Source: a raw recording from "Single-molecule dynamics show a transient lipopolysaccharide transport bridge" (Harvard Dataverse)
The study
The authors film single dye-labelled subunits (LptA, B, C, D or E) of the machine that carries LPS from the inner to the outer membrane in bacteria, inferred to be live Escherichia coli, to follow their motion and spot lifetimes.

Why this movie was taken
It is one of several recordings with an LPS-synthesis (LpxC) inhibitor, with untreated controls. Grey is labelled LptB, the cytoplasmic ATPase of the inner-membrane complex; tag and dye are unknown. Treatment and subunit are inferred from file names; compound, dose and duration are unknown. TIRF lights only the cell side next to the coverslip. Single panel, no cell outlines, no stimulus during filming. 150 frames, 0.50 s apart (0 to 74.8 s), from the start of a 200 s recording. Crop 30.7 µm wide, 0.080 µm per pixel after 2x enlargement; lightly smoothed, static background subtracted, fixed contrast with the brightest objects saturated, no bleach or drift correction. Spots may also vanish by bleaching, blinking or leaving the lit zone; some may be dye on the glass. Brightness and spot counts cannot be compared between movies.

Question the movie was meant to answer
When LPS synthesis is inhibited, how do LptB spots behave over time, and how long do they last in place?

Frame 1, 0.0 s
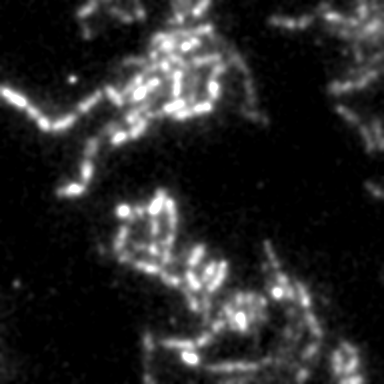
The cells are probably *E. coli* in chains and clumps, and the dye marks LptB, the ATPase on the cytoplasmic face of the inner membrane. From other work, two LptB subunits pair beneath LptF and LptG, with LptC alongside. ATP binding and hydrolysis drive this complex to lift LPS out of the inner membrane and push it along a periplasmic bridge of LptA to LptD and LptE in the outer membrane. A complex locked into a bridge is tethered at both membranes and should stay put, whereas an unbridged one should diffuse in the inner membrane. LpxC catalyses the committed step of lipid A synthesis, so inhibiting it should starve the machine of cargo; the movie asks whether LptB then still holds position, and for how long.

At the start, labelled LptB is so dense that it fills whole rod-shaped cells a couple of micrometres long, joined end to end, and most single molecules cannot be separated. Neighbouring cells differ strongly in signal, from variable labelling, LptB content or closeness to the glass. A few intense foci could be several LptB copies together or dye aggregates, and the isolated spots away from cells are probably dye on the glass. One frame cannot distinguish bound from mobile LptB, nor show an effect of the inhibitor.

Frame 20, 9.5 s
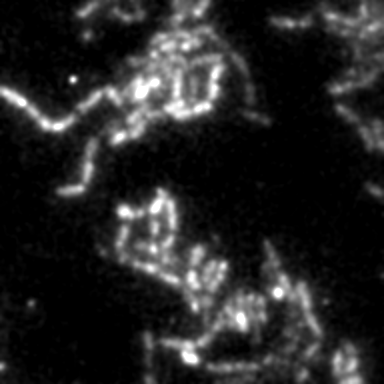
Labelled LptB keeps most of its arrangement over these 9.5 s while the cells stay in place and their summed signal falls by about a tenth, so bleaching is the main trend and local change is the exception. In the hooked chain below the upper clump, the focus near the chain's end weakens within about 4 s and the one further along after about 6 s, leaving LptB spread more evenly through the rods. Inside the upper clump, another focus loses over a third of its signal by 4 s. Diffusion of unbridged LptB through the inner membrane could do this, but so could bleaching or blinking of stationary copies, and crowding prevents following any one molecule.

A few intense foci in the lower clumps hold position throughout. They might be LptB held in place, but aggregates or several copies together would look the same. Of the isolated spots, one stays fixed, as dye on glass should; a fainter one is replaced between 3.0 and 3.5 s by an equally faint spot about 1.8 µm away, so it either detached and resettled or was replaced by another particle. Without the control, none of this can be assigned to LpxC inhibition.

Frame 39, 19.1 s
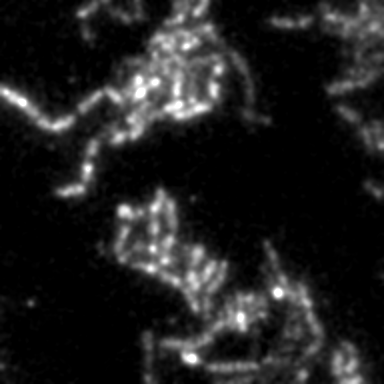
Labelled LptB inside the cells mostly holds its arrangement while the signal falls by a further tenth, and a few sites change against that background. In the large upper clump, an intense patch resolves into three separate foci by about 18 s, and an even band along its far side becomes two spots. The patch's third focus does not brighten as it appears, so stationary copies, perhaps bridged complexes or clusters, are being uncovered as the surrounding signal bleaches or diffuses away. At 19.1 s a focus brightens in the hooked chain within half a second. Bleaching cannot add signal, so LptB probably gathered or slowed there, or a dark dye recovered; a single frame cannot separate these.

The strongest foci in the lower clumps have now stayed put for 19 s, although one shrinks and weakens. Such persistence fits tethering, but also aggregates, and saturation hides partial losses in the brightest.

The fixed off-cell spot drops to a faint remnant in two steps, near 15 and 16 s. It probably carried more than one dye, which bleached or detached from the glass, showing that a spot can end without a complex coming apart; lifetimes inside cells need that correction.

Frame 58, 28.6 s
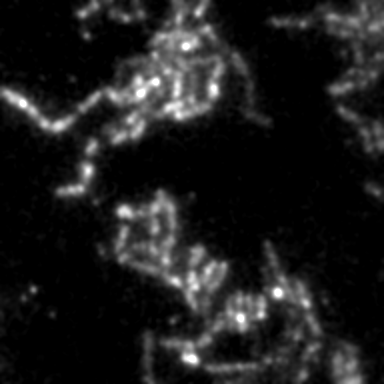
Labelled LptB now separates into sites that last and sites that do not. In the upper clump, one focus near the top dims slightly until about 25 s, then recovers within 1.5 s and stands out as a compact point at the same place, while a patch beside it fades gradually. That small gain is not bleaching; LptB may have joined or slowed there, or a dye recovered. Of the two spots along the clump's far side, one merges into the dim band by about 25 s and the other remains. In the middle clump, a steady focus on the lower edge loses a third of its signal between about 25 and 25.6 s and stays low. A loss that fast could be LptB leaving a bound state and diffusing away, or a few dyes bleaching.

The hooked-chain focus weakens and broadens around 22-24 s, then sharpens at the same place by 27 s. Bleaching alone cannot do that, so blinking, a local exchange of mobile LptB or small changes in height are likelier.

The strongest foci in the lower clumps have lasted 28.6 s, compatible with tethering or aggregates. Off the cells, the faint spot that had settled near 3.5 s ends by about 22 s, and two spots appear about 1 µm from that place at 22.6 s, so labelled material still lands on or moves across the glass.

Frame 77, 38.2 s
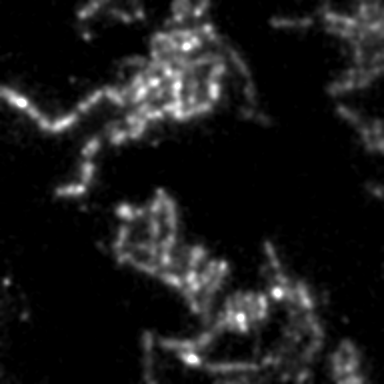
Labelled LptB both leaves and gathers at single sites in this interval. The clearest gain is along the far side of the upper clump, where LptB intensifies into a strong focus at about 32-35 s and then weakens by 38 s. Bleaching could end such a focus but not build it, so local arrival or slowing, dye recovery or a change in height is needed. At the edge of the lower clump a focus likewise brightens within half a second at 36.6 s. In the middle clump a focus that had held steady is cut to about half between 32 and 34 s and does not return, a pace that suggests bleaching of a few dyes or LptB escaping into the mobile pool; crowding hides any departing molecule. In the upper clump, where the long chain joins it, the stronger of two neighbouring foci drops at about 30.6 s but partly recovers by 37 s, so that dip was not simply permanent loss.

The hooked-chain focus is compact at 31.6 s, broadens from 33 s, sharpens again near 37 s and is weaker by 38.2 s. It fits a fluctuating local population better than one permanently anchored complex.

The top focus of the upper clump persists, as do the strongest lower foci, now for 38 s, still compatible with tethering or aggregates. Beyond the hooked chain's end, an off-cell spot appears by 33 s and is gone by about 37 s, so non-cellular dye can mimic a brief binding event. The inhibitor's effect remains unresolved.

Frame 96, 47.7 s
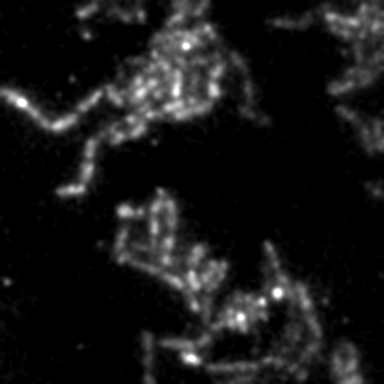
Labelled LptB loses one site for good while other sites come and go. In the upper clump, near its junction with the long chain, a compact focus holds through 42 s, then loses about a quarter of its signal by 43.2 s and does not recover, while its neighbour about 1.5 µm away, which had dipped earlier, is strong again from about 39 to 43 s. Such a local loss is unlikely to be the whole cell leaving the lit zone; bleaching of one or a few dyes or release of LptB into the mobile pool fits better.

The edge of the lower clump shows a repeating site: the focus is strong until about 40 s, spreads out by 42 s, and is compact again by 47 s. Bleaching cannot restore it, so LptB may slow or gather there repeatedly, or dyes blink.

An intense spot beside the lower cells exists in a single frame, at 46.2 s, with nothing at that place half a second before or after. A detector hit or a passing dye particle is far likelier than binding. An off-cell spot above the long chain comes at 42.7 s and goes by 48 s.

The strongest lower foci and the upper clump's top focus persist, again not separating tethering from aggregation.

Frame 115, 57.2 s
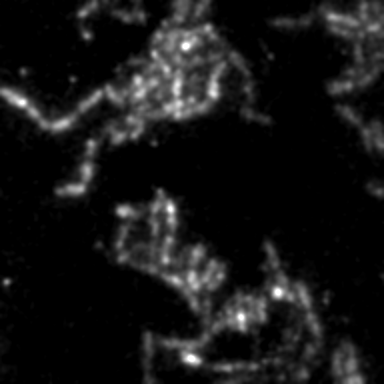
Labelled LptB forms both brief and durable concentrations here. The compact focus at the lower clump's edge spreads from about 49 s and is gone by 51.7 s, so it was a transient encounter, a slowing of mobile LptB, or blinking dye, not a site proven to be held. In the middle clump, a small spot beside the bright end focus falls to about half in one step between 49.7 and 50.2 s, to the surrounding level, while its neighbour remains. So clean a step fits bleaching or LptB release from one or a few molecules better than movement of the whole cell.

A gain follows in the same clump: one side of a rod brightens from about 54 s into a compact focus that is still there at 57.2 s. Bleaching cannot produce this; LptB arriving or slowing, or dye recovery, could.

The long chain's intense focus holds at its place throughout. It is too bright in this display for a modest loss of signal to show, so its steadiness does not prove that no copies left. The upper clump's top focus and the strongest lower foci persist, some dimmer. Beside the long chain an off-cell spot appears at 55.2 s, showing that glass-bound dye still mimics arrivals. Without the control, LpxC inhibition cannot be credited.

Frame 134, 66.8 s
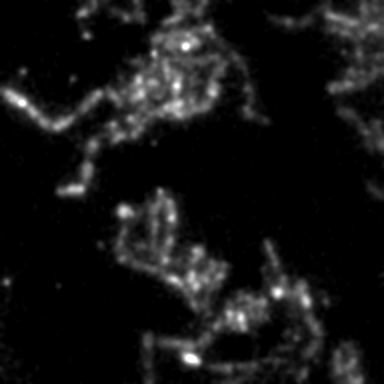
Labelled LptB again shows short- and long-lived concentrations in the same cells. In the middle clump, the focus that formed along a rod weakens after 57.2 s and is gone by about 59 s, so it lasted only some 4-5 s. Transient slowing or crowding of mobile LptB fits, as does a dye that recovered and then bleached; nothing shows a bridge assembling and breaking.

In the upper clump, an elongated streak loses its lower part around 63-64 s, which leaves a compact focus standing out by 66.8 s. That focus is hardly brighter than it was inside the streak, so it is better read as a stationary remainder than as LptB arriving. In the lower clump, by contrast, LptB does gain: signal along the outer rod rises from about 59 s and is strongest at 66.8 s. This requires arrival, slowing, dye recovery or a change in height, not bleaching.

The long chain's focus, the upper clump's top focus and the strongest lower foci reach 66.8 s in place, still compatible with tethering or aggregates.

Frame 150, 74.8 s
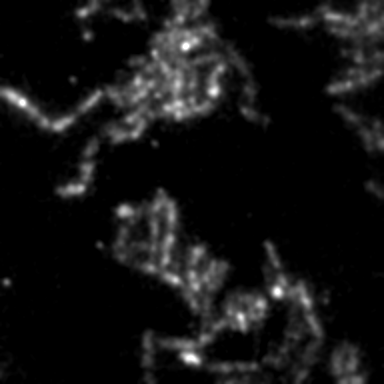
Labelled LptB still keeps most of its arrangement within the cells, with a few sites changing over seconds, and a small set of foci outlasts this 75 s excerpt. In the upper clump, the compact focus left over from the earlier streak weakens from about 69 s and ends as a diffuse streak, so that remainder was not held to the end, or its dyes bleached. Nearby, two foci blend into an oblique band by 69.3 s and partly separate again by 72.3 s, after which one falls by over a third by 74.3 s; mobile LptB exchanging locally, or dyes blinking and bleaching in a crowded membrane, would fit. Along the clump's far side, LptB flashes up for a single frame at 71.3 s and tightens into a sharper focus by 74.8 s, gains that bleaching cannot explain.

An off-cell spot beside the long chain holds until about 69 s and is gone by 69.8 s while its neighbour remains, again showing that a spot's lifetime need not be LptB's residence time.

The long chain's focus, the upper clump's top focus and the strongest lower foci remain in place, some probably since the start. LptB therefore shows mixed persistence under presumed LpxC inhibition, but tethering and aggregation remain unseparated without isolated molecules.

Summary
LptB is the ATPase beneath the inner-membrane LPS extractor. From other work, its ATP cycle drives LPS along an LptA bridge to the outer membrane, and bridging should hold the complex in place. Presumed LpxC inhibition should deprive it of cargo; in *E. coli* treated with one LpxC inhibitor, LptA and LptD levels fell, suggesting that the machine disassembles (PMC8727689).

At 0 s, labelled LptB crowds whole cells. Over 75 s the cells stay put, their signal falls to about half, probably mostly by bleaching, and most of LptB's local pattern is kept. Single sites change against it. By about 18 s a patch in the upper clump resolves into separate foci. One of them fades for good at 42-43 s, while its neighbour's drop at 30.6 s recovers by 39 s. Other sites gain signal: the upper clump's far side intensifies at 32-35 s and again at 74.8 s, and a middle-clump focus forms at about 54 s and is lost by 59 s. Bleaching cannot produce gains, so LptB arrived or slowed there, dyes recovered, or height changed. The strongest lower-clump foci and the upper clump's top focus still occupy their original sites at 74.8 s.

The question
The movie answers only partly. Under presumed LpxC inhibition, LptB spots show mixed persistence: some local concentrations last seconds (the middle-clump focus lasts 4-5 s from 54 s; the lower-edge focus comes and goes), while a few sites last the full 75 s (compare 0.0, 38.2 and 74.8 s).

Beside the untreated recordings the treated pattern is strikingly static. The fine pattern inside cells correlates at 0.83 with itself 10 s later and 0.77 after 70 s here, and at 0.75-0.84 and 0.66-0.73 in three other treated movies, against about 0.5 and 0.28 in two controls, where LptB appears as discrete foci that turn over within seconds. Slower or held LptB would do this. So would more labelled copies overlapping in each treated cell, which average motion away and leave a steady cell outline, or cells impaired by treatment. Copy number is unknown, so the movies do not show that inhibition lengthens a molecule's residence.

These are lifetimes of visible concentrations, not residence times of single LptB molecules. Crowding, bleaching, blinking and aggregates confound them, and off-cell spots also come and go. The long-lived sites are cut off by the excerpt's end.

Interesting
First, some sites brighten repeatedly. The hooked chain's focus sharpens at 19.1, 27.1, 31.6 and 37.1 s at the same place, and the lower clump's edge focus is compact at about 37-40 s, again at 47-48 s, and close to that place at the end. LptB may revisit preferred membrane sites, though blinking or focus changes could do this. Confidence is low to moderate; sparse labelling with two-colour LptB and LptD tracking would test it.

Second, an intense focus sits at an apparent cell end in the middle clump from 0 to 74.8 s, dimming gradually rather than in one step, so it probably holds many dyes. It could be an aggregate, since misfolded proteins gather at poles in other *E. coli* work (PMC3636022), or a cluster of complexes. The persistence is clear, its nature is not; an aggregate marker such as IbpA and stepwise bleaching would help.

Third, neighbouring cells in contact differ strongly in signal throughout, for example the faint curved chain beside the bright upper clump. They may differ in LptB content, dye uptake or closeness to the glass. The difference is clear, the cause is unknown; a membrane dye and a second LptB reporter would separate these.

